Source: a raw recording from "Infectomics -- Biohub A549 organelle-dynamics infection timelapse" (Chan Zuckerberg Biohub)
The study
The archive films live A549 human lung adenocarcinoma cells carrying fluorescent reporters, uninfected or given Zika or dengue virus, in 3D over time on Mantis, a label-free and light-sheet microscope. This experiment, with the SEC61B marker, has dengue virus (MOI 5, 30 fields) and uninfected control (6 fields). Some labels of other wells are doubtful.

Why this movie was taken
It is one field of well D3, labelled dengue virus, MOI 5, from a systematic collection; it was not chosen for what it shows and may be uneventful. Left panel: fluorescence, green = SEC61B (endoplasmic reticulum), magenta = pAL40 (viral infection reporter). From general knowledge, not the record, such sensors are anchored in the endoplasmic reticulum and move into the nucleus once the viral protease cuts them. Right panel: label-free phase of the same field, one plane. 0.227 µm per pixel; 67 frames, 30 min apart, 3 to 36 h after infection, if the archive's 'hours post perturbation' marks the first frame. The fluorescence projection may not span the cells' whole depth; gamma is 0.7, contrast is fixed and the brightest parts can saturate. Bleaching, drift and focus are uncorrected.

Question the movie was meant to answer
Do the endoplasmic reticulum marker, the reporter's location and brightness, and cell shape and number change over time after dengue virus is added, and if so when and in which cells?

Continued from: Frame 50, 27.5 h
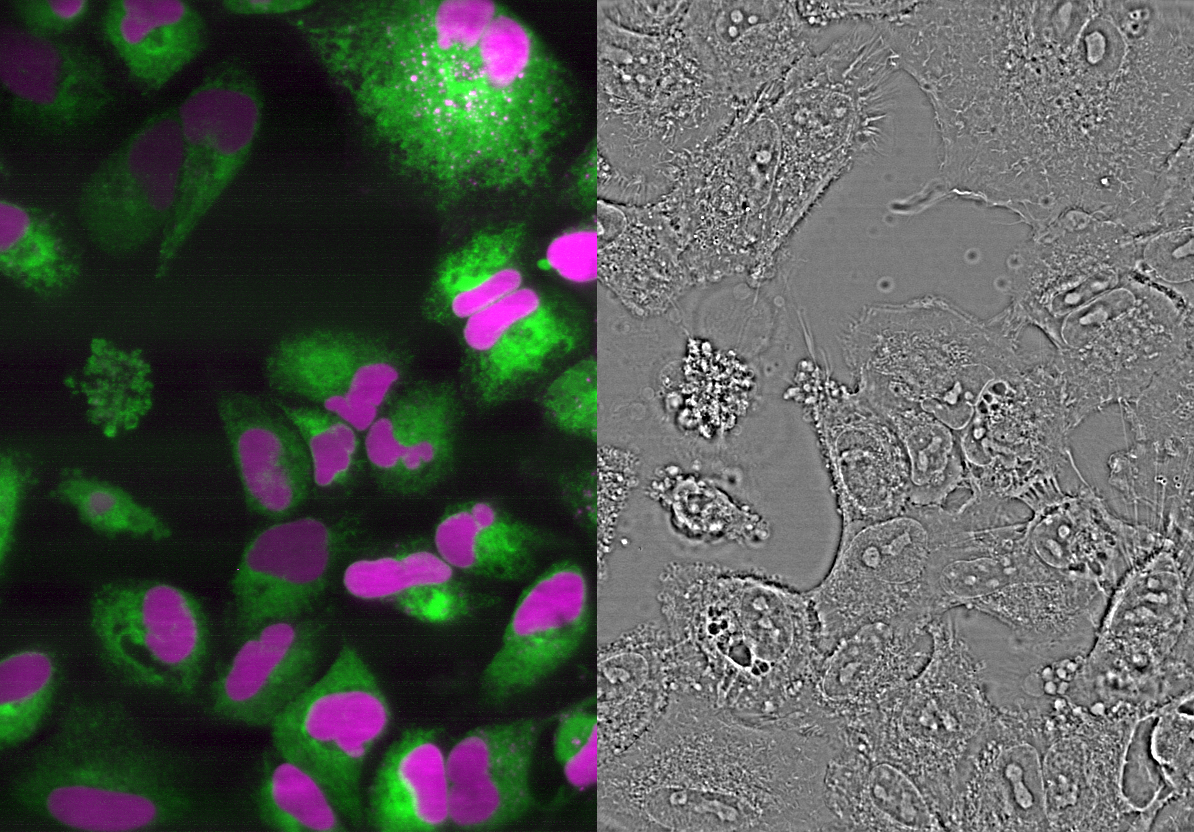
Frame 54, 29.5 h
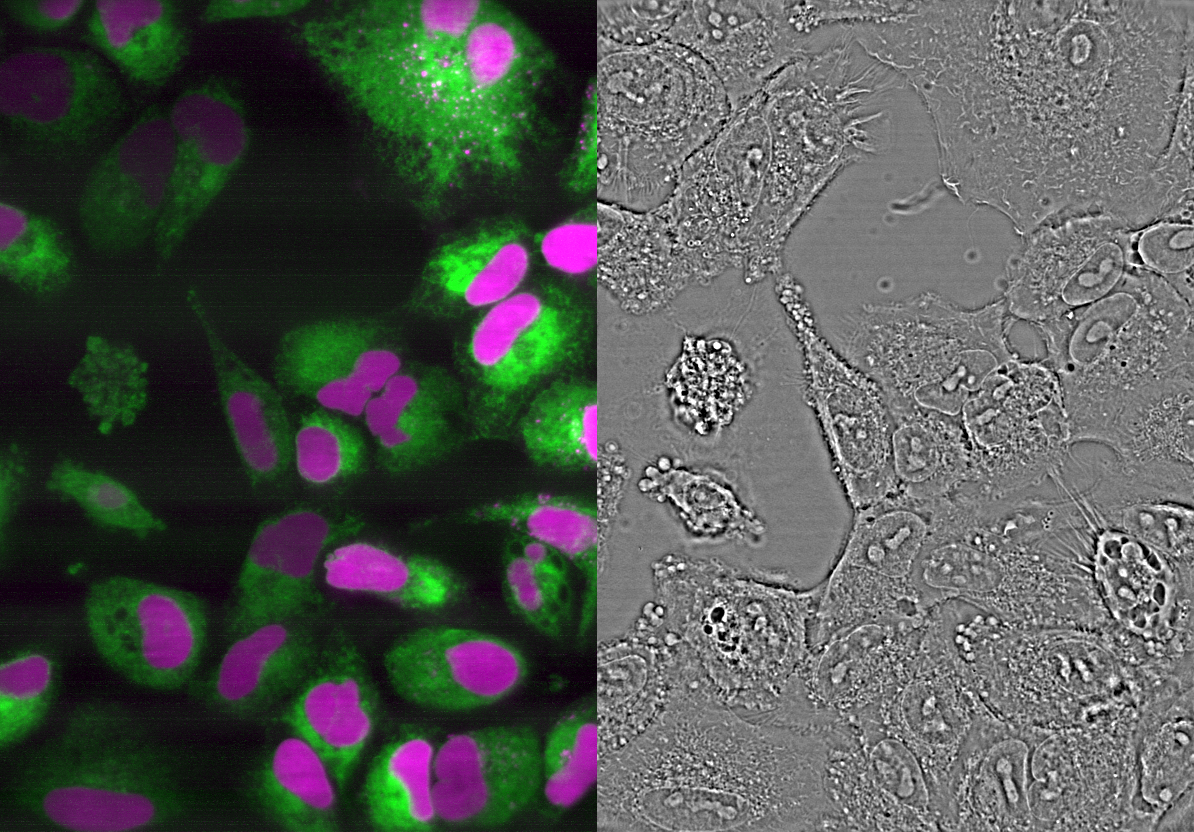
Vacuolation is now accompanied by contraction in the bridging neighbour's lower, lobed-nucleus daughter, the likeliest next cell to die. ER-free vacuoles multiply from 28 h, then the cell withdraws onto taut retraction fibres. By 29.5 h its SEC61B forms thin walls between large vacuoles and its nucleus is small, pinched and dimmer in pAL40, with a separate rounded lobe. Swollen endolysosomes or dilated ER could do this; virus-driven stress is plausible, but the cell has not ruptured. Beside it, the surviving daughter of the 15 h division wrinkles at one end of its nucleus from 28.5 h and its pAL40 turns mottled, without clear release; its sister has already died.

Below the gap, the curved ER-free space instead breaks into smaller vacuoles, so vacuolation alone does not commit a cell to death. The left-hand spindle cell swells pale blebs to 29 h, yet keeps a faint nucleus, leaving its death unconfirmed.

Elsewhere, cells still migrate: the narrow cell extends a long ER-filled process by 29 h, the creased nucleus of the bridging cell's small daughter becomes oval, and the upper-right pair's nuclei separate.

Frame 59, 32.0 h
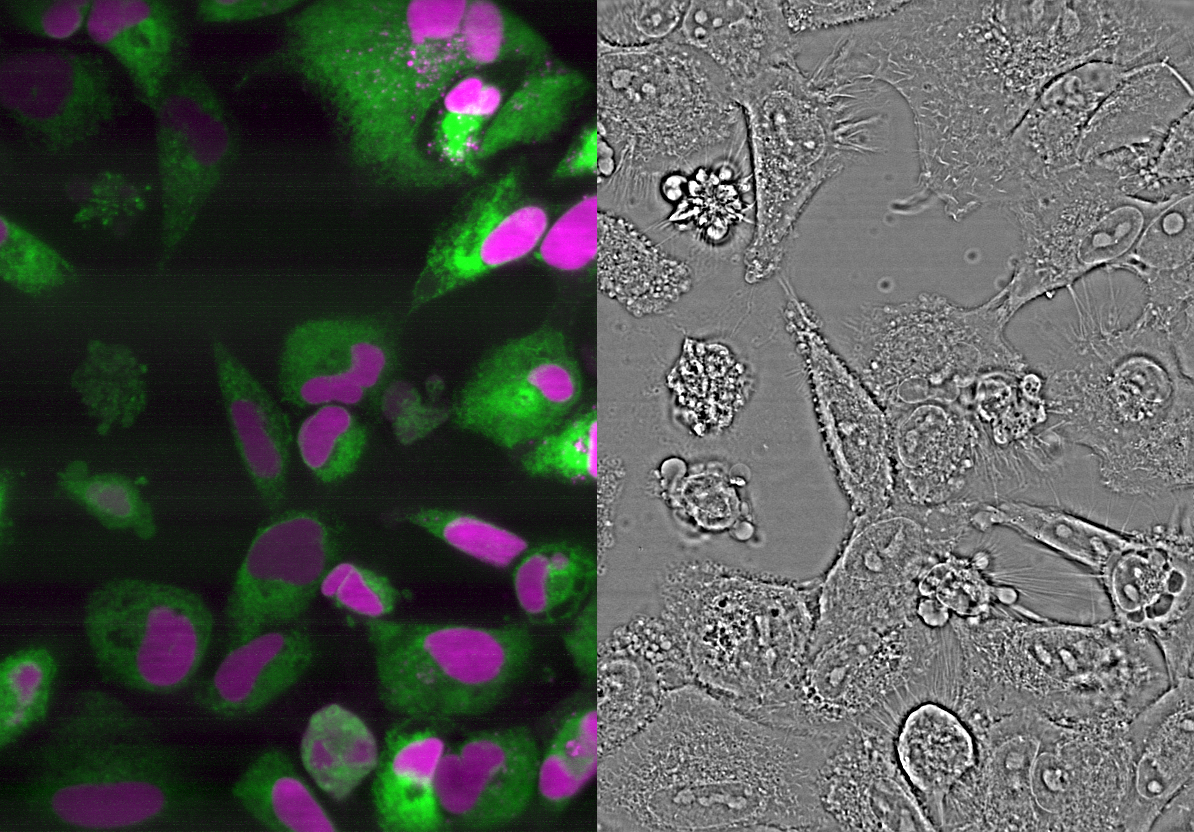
Death now spreads through the field, with most collapses happening within one 30-minute frame interval. One of the upper-left pair, its nuclear pAL40 already faded almost to background over the preceding hours, shrinks into blebbed, SEC61B-speckled fragments by 30.5 h. The right-hand cell of the touching lobed-nucleus pair, the vacuolated cell's sister, collapses at 31 h, and its pAL40 then fades through 32 h while SEC61B remains, probably because soluble reporter leaks out and membrane-anchored protein stays. Both are apoptosis-like; dengue-induced stress is plausible but unproven.

The vacuolated cell does not die next: its nucleus broadens, its ER gathers centrally and large vacuoles still ring its margin in phase at 32 h. Instead, the neighbouring wrinkled-nucleus daughter of the 15 h division abruptly blebs at 32 h, nucleus creased but still pAL40-rich. A lower cell contracts at 31.5 h and is a smooth sphere at 32 h, pAL40 spread through its cytoplasm with patches remaining; mitotic envelope breakdown or dying rupture could explain this.

The lower upper-right daughter migrates away, its nucleus folding, then compacting, as its ER turns diffuse, perhaps early stress.

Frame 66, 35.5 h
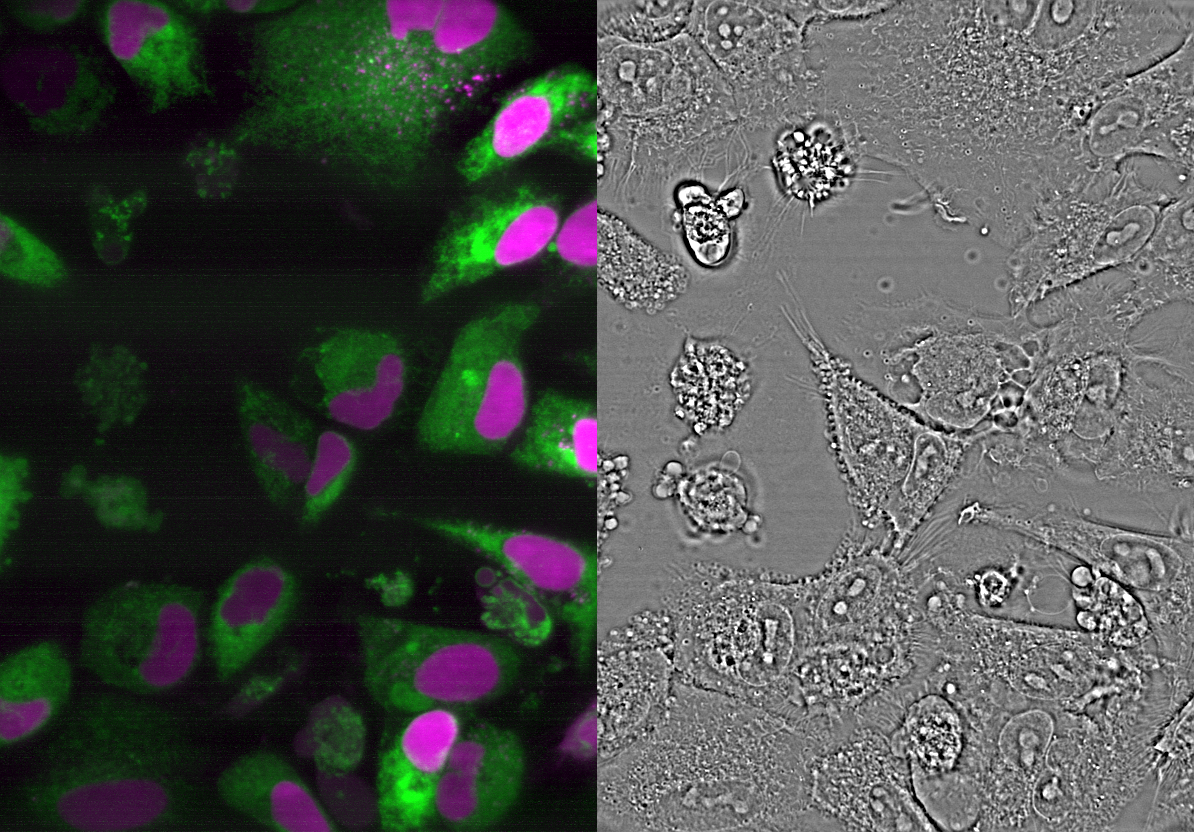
Deaths continue to spread, and the ambiguous lower sphere proves to be one of them: it shrinks into a granular body by 34 h without forming daughters, so its dispersed pAL40 marked dying rupture, not mitosis. The blebbing, wrinkled-nucleus daughter breaks into beads at 32.5 h, rounds up at 33 h, then loses pAL40 as SEC61B debris remains. The surviving upper-left cell, its nucleus already faint, collapses by 34 h. The vacuolated cell rounds up inside a dark rim, ringed by its neighbour's ER, while the neighbour's nucleus bends over it by 34.5 h; this resembles one cell enclosed by another, or simply pressed beneath it. It has ruptured into SEC61B-lined bubbles by 35 h. A lower-left cell, a daughter of the 16.5 h division, gains marginal vacuoles from 32.5 h and loses its nuclear pAL40 by 35 h, and the spindle cell's nucleus fades out too.

Injury can still reverse. In the bridging cell's upper, lobed daughter, the margin vacuolates and nuclear pAL40 halves at 33.5 to 34 h with faint reporter in surrounding blebs, then largely returns at 34.5 h, as if its envelope leaked and resealed, though height could contribute. The lower upper-right daughter's nucleus looks split at 32.5 h, then becomes broad and oval. Many survivors retain nuclear pAL40, so entry precedes death but does not time it.

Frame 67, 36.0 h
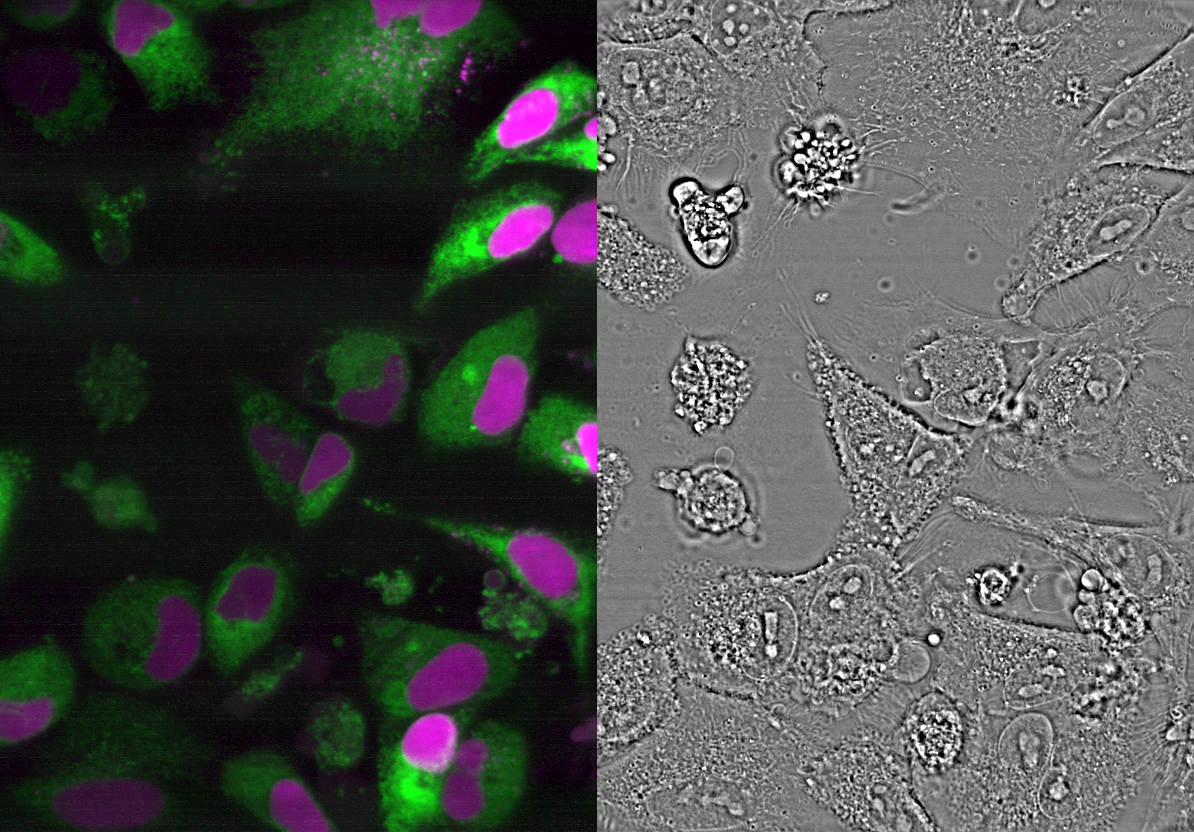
Injury continues in some cells while others stay spread. The central lobed-nucleus cell, a daughter of the bridging cell, relapses: its nuclear pAL40 drops by over a third, much as at 34 h, and a thin SEC61B rim outlines an ER-poor compartment at its margin, probably a bleb or vacuole. A leaking envelope or membrane would explain this, but this cell has recovered before and depth could contribute.

Below, the granular cell that had already lost its nuclear reporter inflates a pale blister holding faint pAL40 but almost no SEC61B, as expected if residual soluble reporter enters a bleb that ER membranes do not. The vacuolated cell's bubbles break down into granular debris, confirming its death, and the lower sphere loses its remaining pAL40 haze and blister. The broad upper cell spreads its ER toward old debris, with no visible uptake.

Over the series, reporter moved into nuclei from about 8 to 14 h, divisions clustered at 15 to 25 h, and deaths appeared from 25.5 h, often after ER or vacuolar change. That order fits dengue protease activity followed by cell injury. Another dengue field shows the same nuclear entry, whereas an uninfected field and one from a control-like well of doubtful label do not, which supports protease cleavage; what kills individual cells remains unproven.

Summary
Dengue builds its proteins and replication sites on ER membranes. A reporter held there would enter the nucleus once viral protease cuts it. At 3 h, these A549 cells have lacy SEC61B-marked ER, pAL40 in cytoplasmic puncta and dimmer nuclei.

From about 8 to 14 h, nuclei gain pAL40 cell by cell as cytoplasmic signal falls; by 17.5 h nearly all visible nuclei are bright. A similar reporter started moving about 8 h after dengue infection in other work (PMC9640912). Cells keep crawling, and several divide between 15 and 25 h. pAL40 disperses at mitosis and refills daughter nuclei within about half an hour, so a soluble, importable pool is present.

The first cell to import reporter turns diffuse in SEC61B at 15 h; another has vacuoles by about 19 h, and a third packs SEC61B into a 7 µm sphere at 21.5 h. Deaths begin at 25.5 h and spread from 30.5 h, reaching about ten cells. Cells contract and bleb, and several lose pAL40 while SEC61B debris remains, probably because soluble reporter leaks out. At 36 h many survivors remain spread with pAL40-positive nuclei. Protease activity followed by injury is the likeliest reading.

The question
Largely yes: all the features change. pAL40 moves from puncta (3 h) into nuclei, first in the isolated pAL40-rich cell (7.5 to 9 h), then in upper, bridging and lower-right cells (to 14 h), and is nearly universal by 17.5 h. SEC61B becomes smoother, vacuole-indented or condensed in some cells from 15 to 22 h, but most ER does not collapse before death. Cell number rises through division and migration, then falls locally through death (25.5 to 36 h). Bright nuclei do not predict when a cell dies, but some nuclei dim for hours first. Another dengue field shows the same nuclear entry. An uninfected field and one from a control-like well of doubtful label do not, and the control-like field shows few deaths. Attribution to dengue is therefore supported but not settled: a dengue-labelled field from the uninfected well's row also shows no entry, so that row is not a clean control, and nothing stains virus. Bleaching, depth and focus limit brightness and ER comparisons.

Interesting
1. Daughters from at least three divisions form deeply lobed nuclei (17 to 19 h). In two lineages that stayed lobed, all four daughters are dead or dying by 35 h; the upper-right pair, whose nuclei smooth from 20 h, survives. Daughters in the control-like field have oval or shallowly bent nuclei. Infection may disturb envelope reassembly, and lobing may mark vulnerable cells; the shapes are clear, the link rests on few cells. Compare daughters in verified uninfected wells, with lamin and tubulin markers.

2. Some nuclei lose reporter long before the cell dies. The first importer loses about two-thirds of its nuclear pAL40 between 15 and 22 h, and the upper pair over four-fifths by about 30 h, while the bridging cell's nucleus holds steady (to 23 h). Dengue can shut down new synthesis, and its protease can damage nuclear pores (PMC7354628); either might do this. The decline is measured, the cause a guess. Add an uncleaved nuclear marker, a synthesis assay and nucleoporin staining.

3. Injury is partly reversible: vacuoles merge and shrink, blebbed cells respread, and one lobed cell's nuclear pAL40 halves at 33.5 to 34 h and largely returns by 34.5 h. Yet a vacuolated cell rounds up, appears enclosed by its neighbour and ruptures by 35 h. Transient envelope leakage and cell-in-cell death are guesses. Use a membrane marker in 3D, caspase and membrane-integrity dyes, and LAMP1 and ER-lumen markers.

